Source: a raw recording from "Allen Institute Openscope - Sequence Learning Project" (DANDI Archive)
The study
Head-fixed mice on a running wheel passively watch three 2 s greyscale natural movie clips (A, B, C) during two-photon imaging of four visual cortical areas at two depths each. Random-order sessions come before and after training on the fixed sequence A-B-C. The collection was made to ask whether cortical neurons come to predict a learned sequence, and whether this is common to several areas.

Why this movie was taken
One of many recordings, not chosen for its content; it may be uneventful. Random-order session after 3 training sessions, 33 min in. Awake male mouse, 103 days (Cux2-CreERT2;Camk2a-tTA;Ai93), posteromedial visual cortex (PM), 163 µm deep. GCaMP6f in upper-layer excitatory neurons brightens when a cell fires. Left: fluorescence, fixed contrast. Right: dF/F against each pixel's median in this clip, 0% black to +33% white; speckle is noise. 142 frames over 59.32 s, about 0.42 s apart, each averaging 4 raw frames, so fast events blur. Smoothed; motion-corrected by the authors; 1.2 µm pixels. Onsets (s): A 2.8, 6.8, 16.8, 18.8, 26.8, 34.8, 38.8, 44.9, 46.9, 48.9; B -1.2, 0.8, 58.9; C 4.8, 8.8, 12.8, 14.8, 22.8, 42.8; grey 10.8, 20.8, 24.8, 28.8, 30.8, 32.8, 36.8, 40.8, 50.9, 52.9, 54.9, 56.9. Running speed 0-1 cm/s.

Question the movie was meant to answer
Which cells, if any, change in fluorescence, when, and is there any relation to the clips or grey screen?

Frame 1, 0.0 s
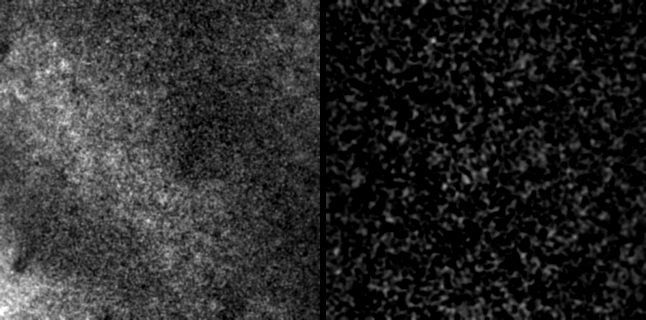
Layer 2/3 excitatory neurons of PM, a higher visual area, receive input from primary visual cortex along with local and top-down connections, and fire sparsely when a stimulus or internal state drives them. Each spike opens voltage-gated calcium channels. The calcium binds GCaMP6f, which brightens within tens to hundreds of milliseconds and fades over roughly a second or less, so a firing cell should appear as a soma-sized flash, with neuropil reporting pooled activity of dendrites and axons. Here the clips come in random order after three training sessions, which probes whether cells respond to a clip itself, to grey, or to a violated expectation; a single minute with few repeats can only hint at this.

The mouse is nearly still and has been viewing clip B for 1.2 s. The tissue shows diffuse baseline GCaMP fluorescence, mostly neuropil with a few small bright spots, and few somata can be outlined. The broad dim zones are probably shadows of overlying blood vessels or uneven expression, rather than silent cortex. In dF/F, faint patches barely exceed the photon noise, and no neuron is convincingly active. Quiet cells are expected with sparse firing, but weak signal could also hide small responses.

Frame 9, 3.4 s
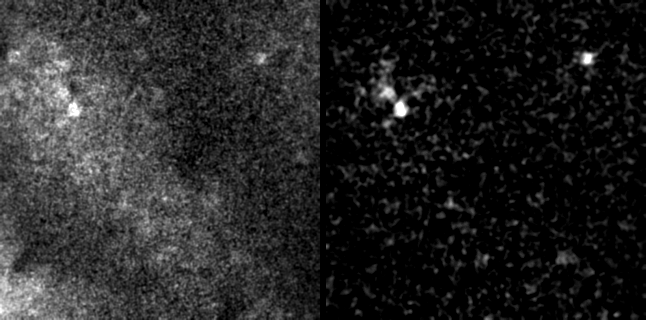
A few PM neurons fire together early in clip A. Between 2.9 and 3.4 s, about 0.1 to 0.6 s after the clip's onset, one soma brightens strongly, by about 34% of its baseline, and so does a second one far across the field. The rise is visible in raw fluorescence as well as dF/F, so it is a genuine calcium transient, probably a short burst of spikes. The patchier glow beside the brighter soma could be a neighbouring cell slightly out of focus, or its own dendrites and nearby neuropil.

The delay fits visual input reaching PM and GCaMP6f then reporting it, but spontaneous firing could also coincide with a single onset; the later A presentations will test this.

Clip B has already passed such a test once. At 0.4 s, 1.6 s into the first B, a soma near the centre and a weaker site far from it flashed, and they were back near baseline by 1.3 s. Both fired again at the same places at 2.5 s, 1.7 s into the second B. Two cells returning at one moment of the clip suggests visual drive by the end of B. Most neurons stay silent, and the mouse is nearly still, so running is an unlikely driver.

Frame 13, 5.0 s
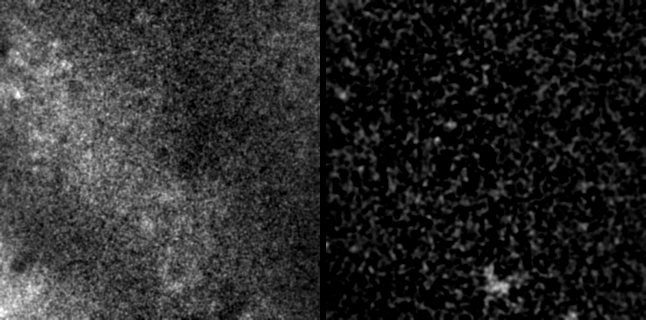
The PM neurons that fired early in clip A stop separately, so they don't behave as one synchronous group. The brighter soma dims by 3.8 s and fires again at 4.2 s, about 1.4 s into A, probably in a second short burst. The distant soma stays bright through 3.8 s and is quiet by 4.2 s. The glow beside the first soma does not return with its second transient, so it more likely came from a neighbouring cell or neuropil than from that neuron's own dendrites. A much smaller spot also flashes at 4.2 s, possibly a dendrite or a soma only grazed by the focal plane.

By 4.6 s these signals have fallen back into the noise before A ends, as expected for GCaMP6f after brief firing. At 5.0 s, about 0.2 s after C begins, a broad, branching patch brightens elsewhere, probably neuropil or an out-of-focus neuron. That frame may also span the switch, so a link to C is only a guess.

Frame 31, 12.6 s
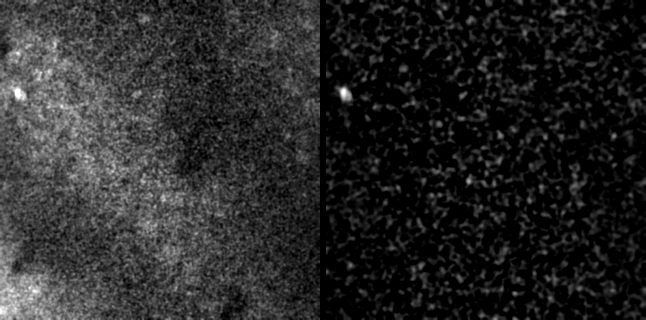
A PM neuron at the field edge becomes active in the middle of the grey period and keeps firing. Its compact signal appears in both raw fluorescence and dF/F from 11.8 s, about 1 s after grey began, and is still strong at 12.6 s. The same spot is faintly bright at rest, which suggests a soma or thick process with high baseline GCaMP. C is due only at 12.8 s, so this firing is not a response to it. Spontaneous firing is the simplest explanation; anticipation is only a guess, since the order is random.

Clip C has its own early cells. The branching patch of 5.0 s becomes a bright compact soma at 5.5 s, 0.7 s into C, with the edge neuron active beside it in time, and it fades by 6.3 s. At 9.3 s, 0.5 s into the second C, the same soma fires again at similar strength (about 36% against 42%), while the edge neuron does not. Another soma fires late in the first C, at 6.7 s.

In the second A, the strongest soma of the first A returns weakly at 7.2 s and other sites follow at 7.6 s. This is a smaller response, rather than none. A small spot at 11.4 s shows that activity continues without a clip.

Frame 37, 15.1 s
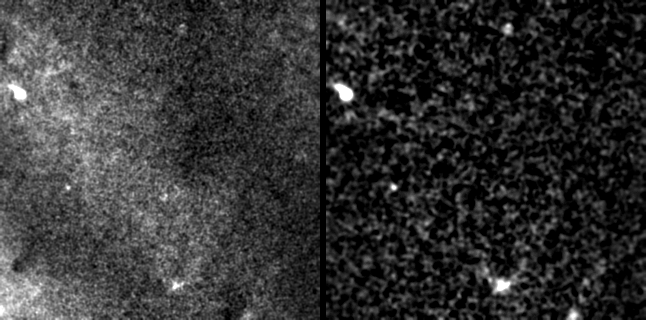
The PM neuron that began firing in grey keeps firing into clip C, then bursts again just after C repeats. Its calcium stays high from 13.0 to 13.9 s, declines at 14.3 s and is near baseline by 14.7 s. It is strong again at 15.1 s, about 0.3 s after the second onset. The extension beside it appears at 13.5 and 15.1 s but not at 13.9 s, so it may be a proximal dendrite or an adjoining cell.

A distant soma flashes in the same two frames, after a faint rise at 13.0 s, and is nearly silent between them. It stands where the soma of 5.5 and 9.3 s stood, so it has now fired within 0.7 s of all four C onsets and not in A, which makes visual drive by C the best explanation for it. The edge neuron also fired in the first C, but not in the second, and here it started before C, so clip and internal drive may both act on it. Weaker spots, one flickering from 14.3 to 15.1 s, follow their own timing; a site there was also faintly active late in the first C, at 6.3 s.

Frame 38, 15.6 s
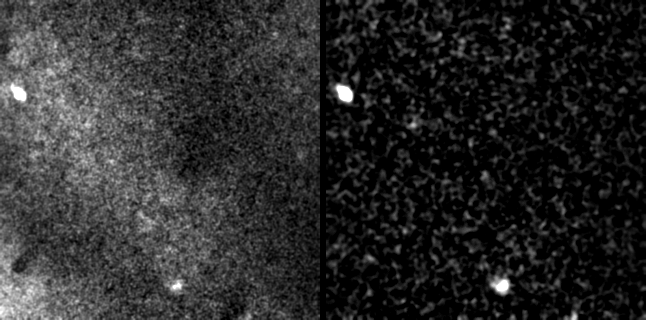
The two strongest PM neurons stay active into the middle of the repeated clip C, while weaker sites fall silent. At 15.6 s, about 0.8 s after onset, both somata remain bright in raw fluorescence and dF/F. GCaMP6f would usually dim noticeably over 0.4 s after one brief burst, so both probably kept spiking, although saturated display in their bright cores could hide some decay.

The signal alongside each soma shrinks, leaving more compact cell bodies. These side signals may be dendrites or adjoining neuropil, where calcium can clear faster than in a soma, or separate cells that have stopped firing. The spot that flickered from 14.3 s has nearly gone, as has most of the other weak activity, so there is no general rise across PM.

The distant soma has now been bright 0.5 to 0.8 s into all four C clips (5.5, 9.3, 13.5 and 15.6 s), here most strongly of all, at about 51% above baseline. Four returns at one moment of the clip argue for visual drive rather than a spontaneous episode. The edge neuron joined in three of the four but also fired in grey, so its drive is less specific.

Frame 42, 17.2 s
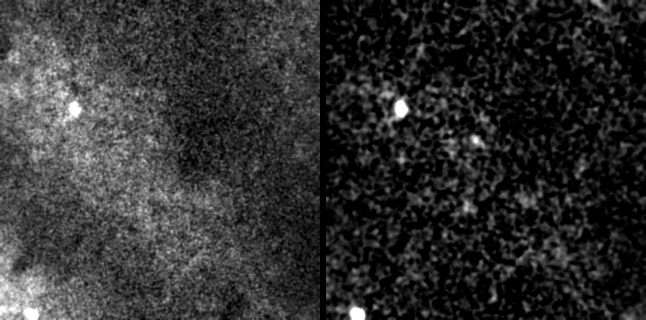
PM's active set turns over as C gives way to A: the two C-period neurons fall silent and two others fire. The distant soma has almost lost its signal by 16.0 s, while its partner fades stepwise and reaches the noise by 16.8 s, so their spiking stopped or dropped at different times, still within C. The site that flickered from 14.3 s flashes again at 16.4 s, 1.6 s into C; it was active late in the preceding C too, so it may prefer the end of the clip.

At 17.2 s, about 0.4 s into A, two compact somata shine in raw fluorescence and dF/F. One was undetectable at 16.8 s, and it is the soma that led the first A at 3.4 s and returned weakly at 7.2 s, so it has now fired early in three of three A clips. The other was already faint at 16.8 s, so it may have begun before A could reach PM, although that averaged frame may span the onset. Weaker sites and a slight diffuse rise in dF/F suggest some neuropil input too, but screen light or a small focus shift could add to it.

The switch therefore fits clip-selective firing, with separate cells for C and A.

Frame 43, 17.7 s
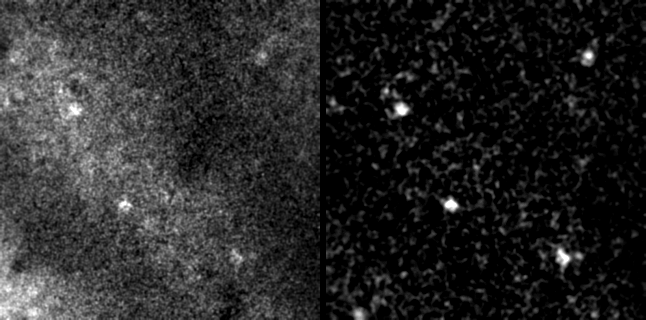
Different PM neurons fire at successive moments of clip A rather than in one shared onset burst. At 17.7 s, about 0.9 s into A, three sites that were at noise level 0.4 s earlier brighten in both raw fluorescence and dF/F. They are well separated across the field, so spillover from one cell cannot explain them. One has a fainter companion, perhaps a dendrite or a neighbouring cell.

Of the two early somata, one has dimmed a great deal, as expected for GCaMP6f once a short burst ends. The other is still strong, so it probably fired more spikes.

The slight diffuse rise has also gone while the new cells are bright, so these cells are not just part of a field-wide brightening. All three sites were also active 0.6 to 1.0 s into the first A, one of them as that clip's distant soma. In mouse V1, single neurons respond to a repeated natural movie in sparse episodes fixed in time (PMC8397750), and this stagger suggests that PM does something similar. Coincident spontaneous firing is now a poor explanation for the same cells returning at the same stage of the clip.

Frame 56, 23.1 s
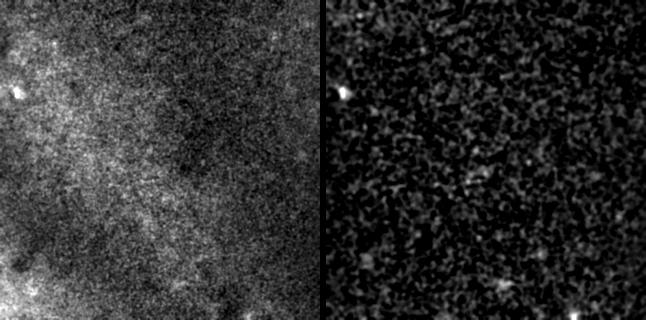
PM repeats its activity when clip A returns at once, which supports a response to the clip. By 18.5 s, late in the first A of this pair, only one soma still holds calcium. At 19.4 s, about 0.6 s into the repeat, sites that had been dark at 18.5 s light up again where they were in the first A. A soma at the field edge fires as strongly as it did at 17.2 s, about 34% above baseline, while others return more weakly, one as a stretched patch that may be dendrite or neuropil. The diffuse signal dips by about 3% at this moment, so field-wide brightening cannot explain the return. The unequal strengths suggest variable responses or adaptation.

Nearly all are silent by 20.2 s, still within A, and grey brings only small flashes, one from a soma at 21.5 s. At 23.1 s, about 0.3 s into C, two compact cells at the field edges fire from noise level, and the distant soma of the earlier C clips rises more weakly. All three stand where cells fired early in C before, so the set that returns is the one belonging to C, which fits visual drive. The faint diffuse rise could be neuropil input or light from the screen.

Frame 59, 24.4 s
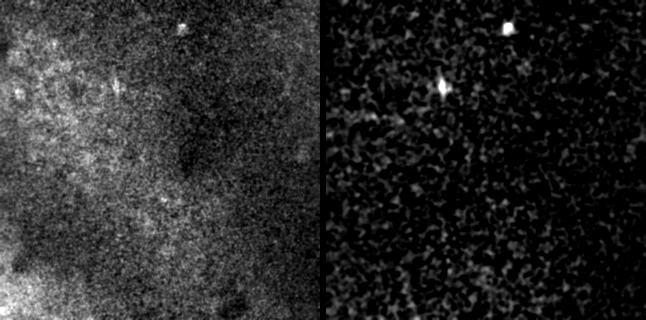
PM neurons hand activity from one small set to another during clip C. The two edge cells that fired early stop at different times: one is nearly at noise level by 23.6 s, while the other stays bright then and has almost returned to baseline by 24.0 s. Its longer signal probably means more spikes.

At 24.0 s, about 1.2 s into C, a different soma flashes and is gone by 24.4 s, consistent with a brief burst and GCaMP6f's fast decay. Another soma, faint at 24.0 s, peaks at 24.4 s alongside an elongated cell that was undetectable 0.4 s before. The elongation and small side protrusion suggest a soma with a proximal dendrite, though neuropil could add to it. The background does not rise with them, so the firing is local.

All this precedes grey at 24.8 s. The late pair stands where sites were active 1.5 to 1.9 s into earlier C clips, at 6.3 to 6.7 s, 14.3 to 14.7 s and 16.4 s, more weakly then. Early and late cells thus keep their order from one C to the next, as expected if each is tuned to a moment of the clip.

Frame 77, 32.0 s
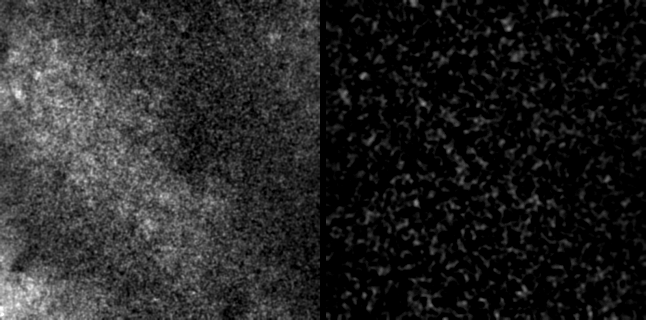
PM falls quiet after the C burst, responds weakly to one A presentation, and is nearly silent through the grey on either side. By 25.7 s, 0.9 s into grey, the two cells bright at 24.4 s are at noise level, as expected once spiking stops and GCaMP6f releases calcium. A small soma elsewhere brightens then in both raw fluorescence and dF/F, at the place that flashed in the earlier grey at 21.5 s. It is gone by 26.9 s.

Clip A still recruits its usual cells. The soma that leads A starts faintly at 26.9 s and reaches about 19% above baseline at 27.3 s, 0.5 s into the clip. Two others follow at 27.8 s, at 17 and 13%. All are weaker than in the stronger A clips and silent by 28.2 s, so gain varies while the order holds. The diffuse signal falls late in this A as in the earlier ones, by a similar amount in bright and dim tissue, which points to screen light more than to neuropil or focus.

The extended grey then brings only marginal flecks, apart from a small rise in the edge neuron near 31.6 s, so sparse firing continues weakly.

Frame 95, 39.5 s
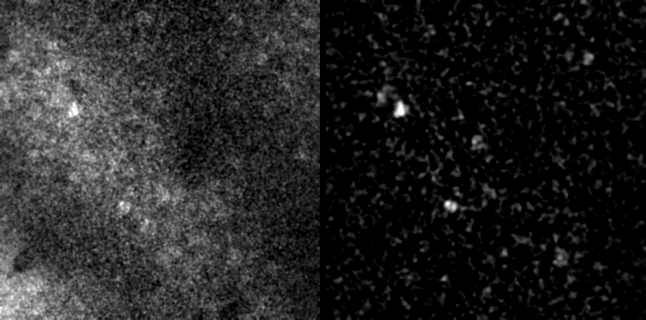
PM repeats most of its A-active set across two further presentations. The leading soma and its neighbour brighten at 35.3 s, 0.5 s into A, and three separated sites peak at 35.8 s, having been at noise level at 34.5 s. The leader dims at 35.8 s and rises again at 36.2 s, 1.4 s in, as it did in the first A at 4.2 s. All are silent by 37.0 s and at 38.3 s, in grey, then return at the same places from 39.1 to 39.5 s. The leader fires first and strongly, at about 40%, together with an edge soma that had been weak in the clip before; the three later sites are weaker than before. The same cells have now responded in all seven A clips with varying strength, which makes visual drive by A very likely.

Grey has its own activity. A site at one field corner glows for about 2 s around 33.7 s. A soma faintly active at 37.0 s is intense from 37.4 to 38.3 s and gone by 39.5 s, and another at the field margin joins it at 38.3 to 38.7 s. The first soma also fired, more weakly, soon after clips gave way to grey at 21.5 and 25.7 s, so a delayed response to a clip's end is possible beside spontaneous firing.

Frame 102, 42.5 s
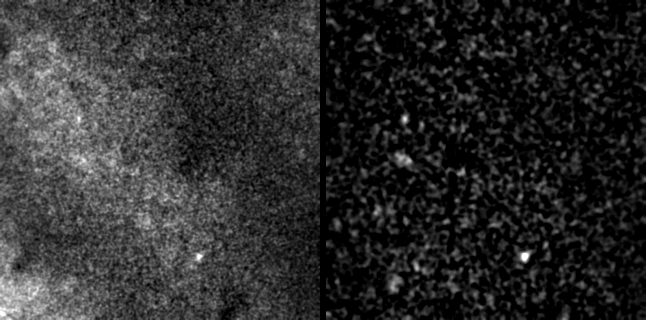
PM neurons stop firing midway through clip A, and a different small set becomes active late in grey. By 40.0 s, 1.2 s into A, only the strongest cell still holds a little calcium, and by 40.4 s every site is at noise level. This fast, shared fall fits brief bursts confined to one part of the clip, as in the preceding A clips, and adds to the case for a response to A.

Grey begins at 40.8 s with no active soma. A faint diffuse rise in dF/F by 41.7 s could be neuropil activity, a focus shift or recovery from the dimming that accompanies late A. At 42.1 s a tiny spot, probably a process or grazed soma, lights up with a broader patch nearby. Both persist at 42.5 s, when a distant compact cell flashes from noise level in raw fluorescence and dF/F. C starts only at 42.8 s, and this cell fired in none of the earlier C clips, so spontaneous firing is likelier than a response to C; a delayed effect of grey remains possible.

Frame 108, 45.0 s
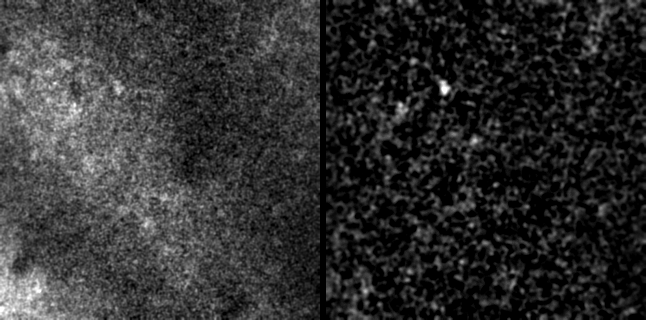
PM neurons fire in two small waves during clip C, separated by a lull. The compact cell that began late in grey stays bright at 42.9 s and is at noise level by 43.3 s, so its activity only ran into the clip.

At 43.3 s, about 0.5 s into C, two cells at the field edges brighten from noise, and the distant soma that leads C barely rises. One edge cell is gone by 43.8 s and the other has faded, while a weaker spot flashes elsewhere, about 1 s into C. At 44.2 s no site is strongly active. At 44.6 s, 1.8 s into C, two somata fire strongly, one elongated, perhaps including a proximal dendrite. At 45.0 s one is lost in noise and the other is smaller but still bright, probably calcium left from C, since A began only 0.1 s before.

Edge cells early, one soma in the middle, then a pair with an elongated member late, is the order seen in C from 23.1 s, and the positions match, so these are very probably the same cells. The repeat supports tuning to moments of C. The weak leader and strong late pair show that each moment's response varies in size on its own.

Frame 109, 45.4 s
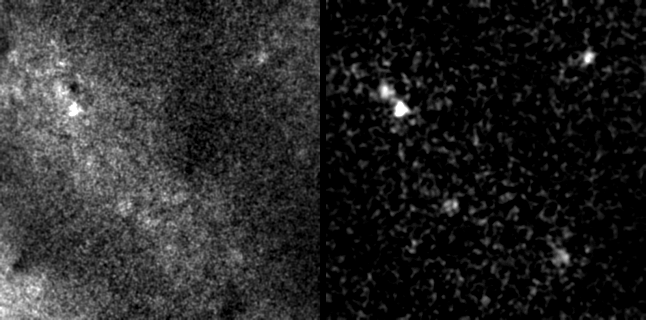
The set of PM neurons that belongs to clip A fires again as the last C-period cell goes quiet. At 45.4 s, about 0.5 s after A's onset, one soma fires strongly in both raw fluorescence and dF/F, with a weaker neighbour beside it and another compact cell far across the field. The two neighbours are separate bright bodies, so they are probably two cells, although neuropil could add to the weaker one. Two fainter sites also rise, one a soma-sized ring, as expected when GCaMP6f fills the cytoplasm but is excluded from the nucleus.

The diffuse dF/F falls slightly, so these are local events. The strongest soma was already faint at 45.0 s, 0.1 s after onset, but silent at 44.6 s. It began equally early in the A clips at 26.8 and 34.8 s, so the averaged frame probably extends past the onset and this is a fast response rather than an earlier start. All five sites stand where cells fired in the preceding A clips, so this is the same group recruited once more; A's immediate repeat at 46.9 s will show how well it holds up.

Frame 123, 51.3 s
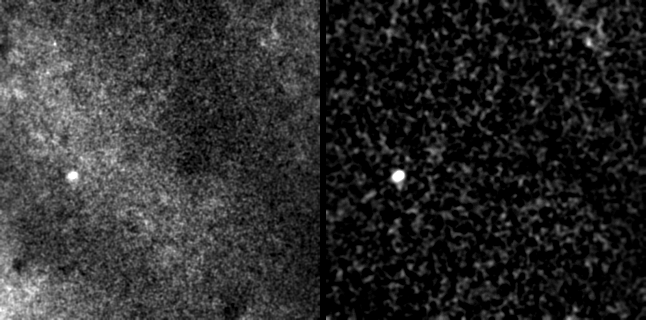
PM neurons reactivate as the same small group each time clip A repeats, so the response survives three presentations in a row. The neighbouring pair, the ring-shaped soma and the two distant cells, all bright at 45.4 s, are at or near noise at 46.3 s, 1.4 s into A. At 47.5 s, 0.6 s into the repeat, all return at the same places. They are silent at 48.4 s; the pair is visible at 49.2 s, 0.3 s into the third A, and the other three follow at 49.6 s. The pair's leader brightens once more at 50.1 s, 1.2 s in. Firing early in A and silence later suit visual drive locked to part of the clip. Repetition does not weaken the group as a whole: the ring-shaped soma grows slightly, from about 19 to 22 to 26%, while the cell far across the field drops by half.

At 51.3 s, 0.4 s into grey, a different compact soma fires strongly, with a small branching process active far away. The soma is the one that fired in grey from 37.0 to 38.7 s, again after A, and it was silent in the clips between. It may respond to the change from clip to grey, although it did not fire after the A that ended at 28.8 or 40.8 s, and spontaneous firing remains possible.

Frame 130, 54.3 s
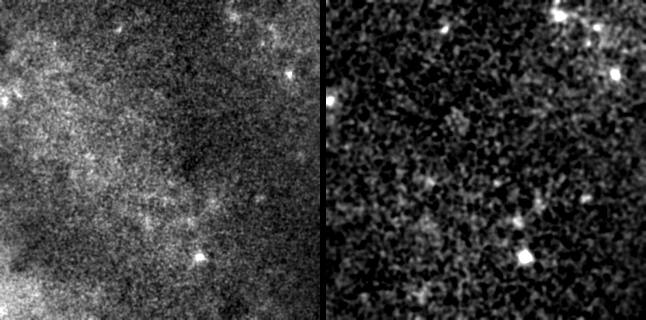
PM neurons sustain and then broaden their firing with no clip on screen, so much of this activity is probably spontaneous. The soma active early in grey stays near its peak through 52.6 s, 1.7 s after grey began. GCaMP6f would already be dimming after one brief burst, so this cell probably kept spiking; its signal then falls stepwise and is only marginal by 54.3 s. The edge neuron, seen before in C and in grey, flashes at 53.0 s and is gone by 53.4 s. Grey had merely continued into a second period at 52.9 s, presumably without a visible change to drive it.

At 53.9 s two nearby sites rise from noise; the stronger is the compact cell that fired late in grey at 42.5 s. By 54.3 s it is stronger still and the other has faded, while many separated spots, somata or processes, light up across the field in dF/F, the strongest also in raw fluorescence. This is the widest co-activation so far, and few of its sites belong to the A or C groups. The diffuse signal rises with it by about 4%, the largest rise so far. Shared input, perhaps from a change in internal state, could cause this, but fine tissue texture matches the average least well in this frame, so a brief focus shift probably contributes; the mouse is nearly still.

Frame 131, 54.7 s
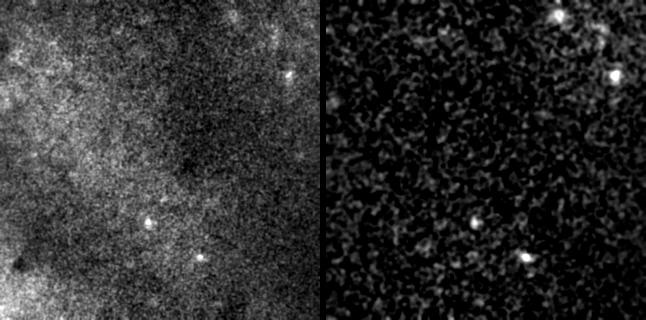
PM's wide co-activation in grey collapses within about 0.4 s to a few cells, while one more neuron joins. By 54.7 s, still in grey and before the 54.9 s onset, the weaker sites across the field, including one at the far edge, have dropped into the noise, and the diffuse dF/F has fallen with them. That joint fall fits a brief wave of shared input ending, though a focus shift would also dim faint signals together.

The strong cells hold more calcium. One soma is about as bright as before, so it probably kept spiking; another has contracted to a smaller core, as expected when firing stops and GCaMP6f decays; a third loses the branching signal around it, probably dendrite or neuropil clearing faster.

The new soma shines clearly in raw fluorescence but only moderately in dF/F, which suggests a high resting signal. With nothing changing on screen, spontaneous firing remains the simplest explanation.

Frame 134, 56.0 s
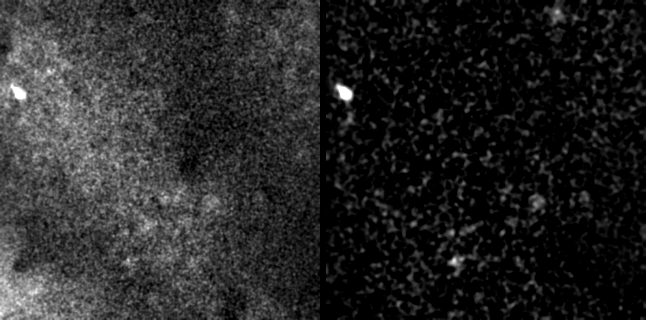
PM's co-active group falls silent and a single neuron then fires intensely, all without a clip on screen. By 55.1 s three of the four strong cells have dropped to or near noise, as expected if their bursts were brief and GCaMP6f released its calcium quickly, though a small focus shift could exaggerate the fall. The late joiner lasts longest: it is dimmer at 55.1 s and almost gone in dF/F by 55.5 s, yet still faintly visible in raw fluorescence, which supports a high resting signal.

A cell at the field edge, just detectable at 55.5 s, saturates both views by 56.0 s, probably through a strong burst of spikes. Its tapered extension suggests a proximal dendrite. A faint site far away also persists through these two frames, probably a weakly active soma or process.

The edge cell peaks about 1.1 s into a third successive grey period, so spontaneous firing remains likelier than a visual response. The diffuse signal does not rise with it, so this is not another broad wave.

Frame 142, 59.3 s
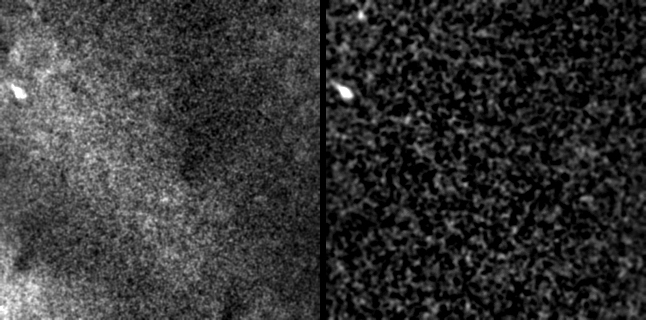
PM's edge neuron stops firing, and the population stays quiet through the rest of grey until the same cell bursts again early in clip B. Its calcium falls from saturating at 56.0 s to a dim core at 56.4 s and to noise by 57.2 s, as expected for GCaMP6f once a burst ends. The faint distant site has also gone by 56.4 s. No soma is clearly active from 57.2 to 58.9 s, although grey merely continues at 56.9 s.

At 59.3 s, about 0.4 s into B, the edge cell is again intense in raw fluorescence and dF/F, with the same tapered extension, probably a proximal dendrite. A small site elsewhere brightens too, perhaps a process or grazed soma. The silence at 58.9 s makes the timing fit visual drive by B, but the cell stayed at noise at the same stage of the earlier B, near 1.3 s, and its equally strong burst in grey shows that it can fire without a clip. Internal drive is therefore at least as likely. The diffuse dF/F rise of about 3% resembles the one early in that earlier B, so light from the screen or neuropil input tied to the clip could explain it.

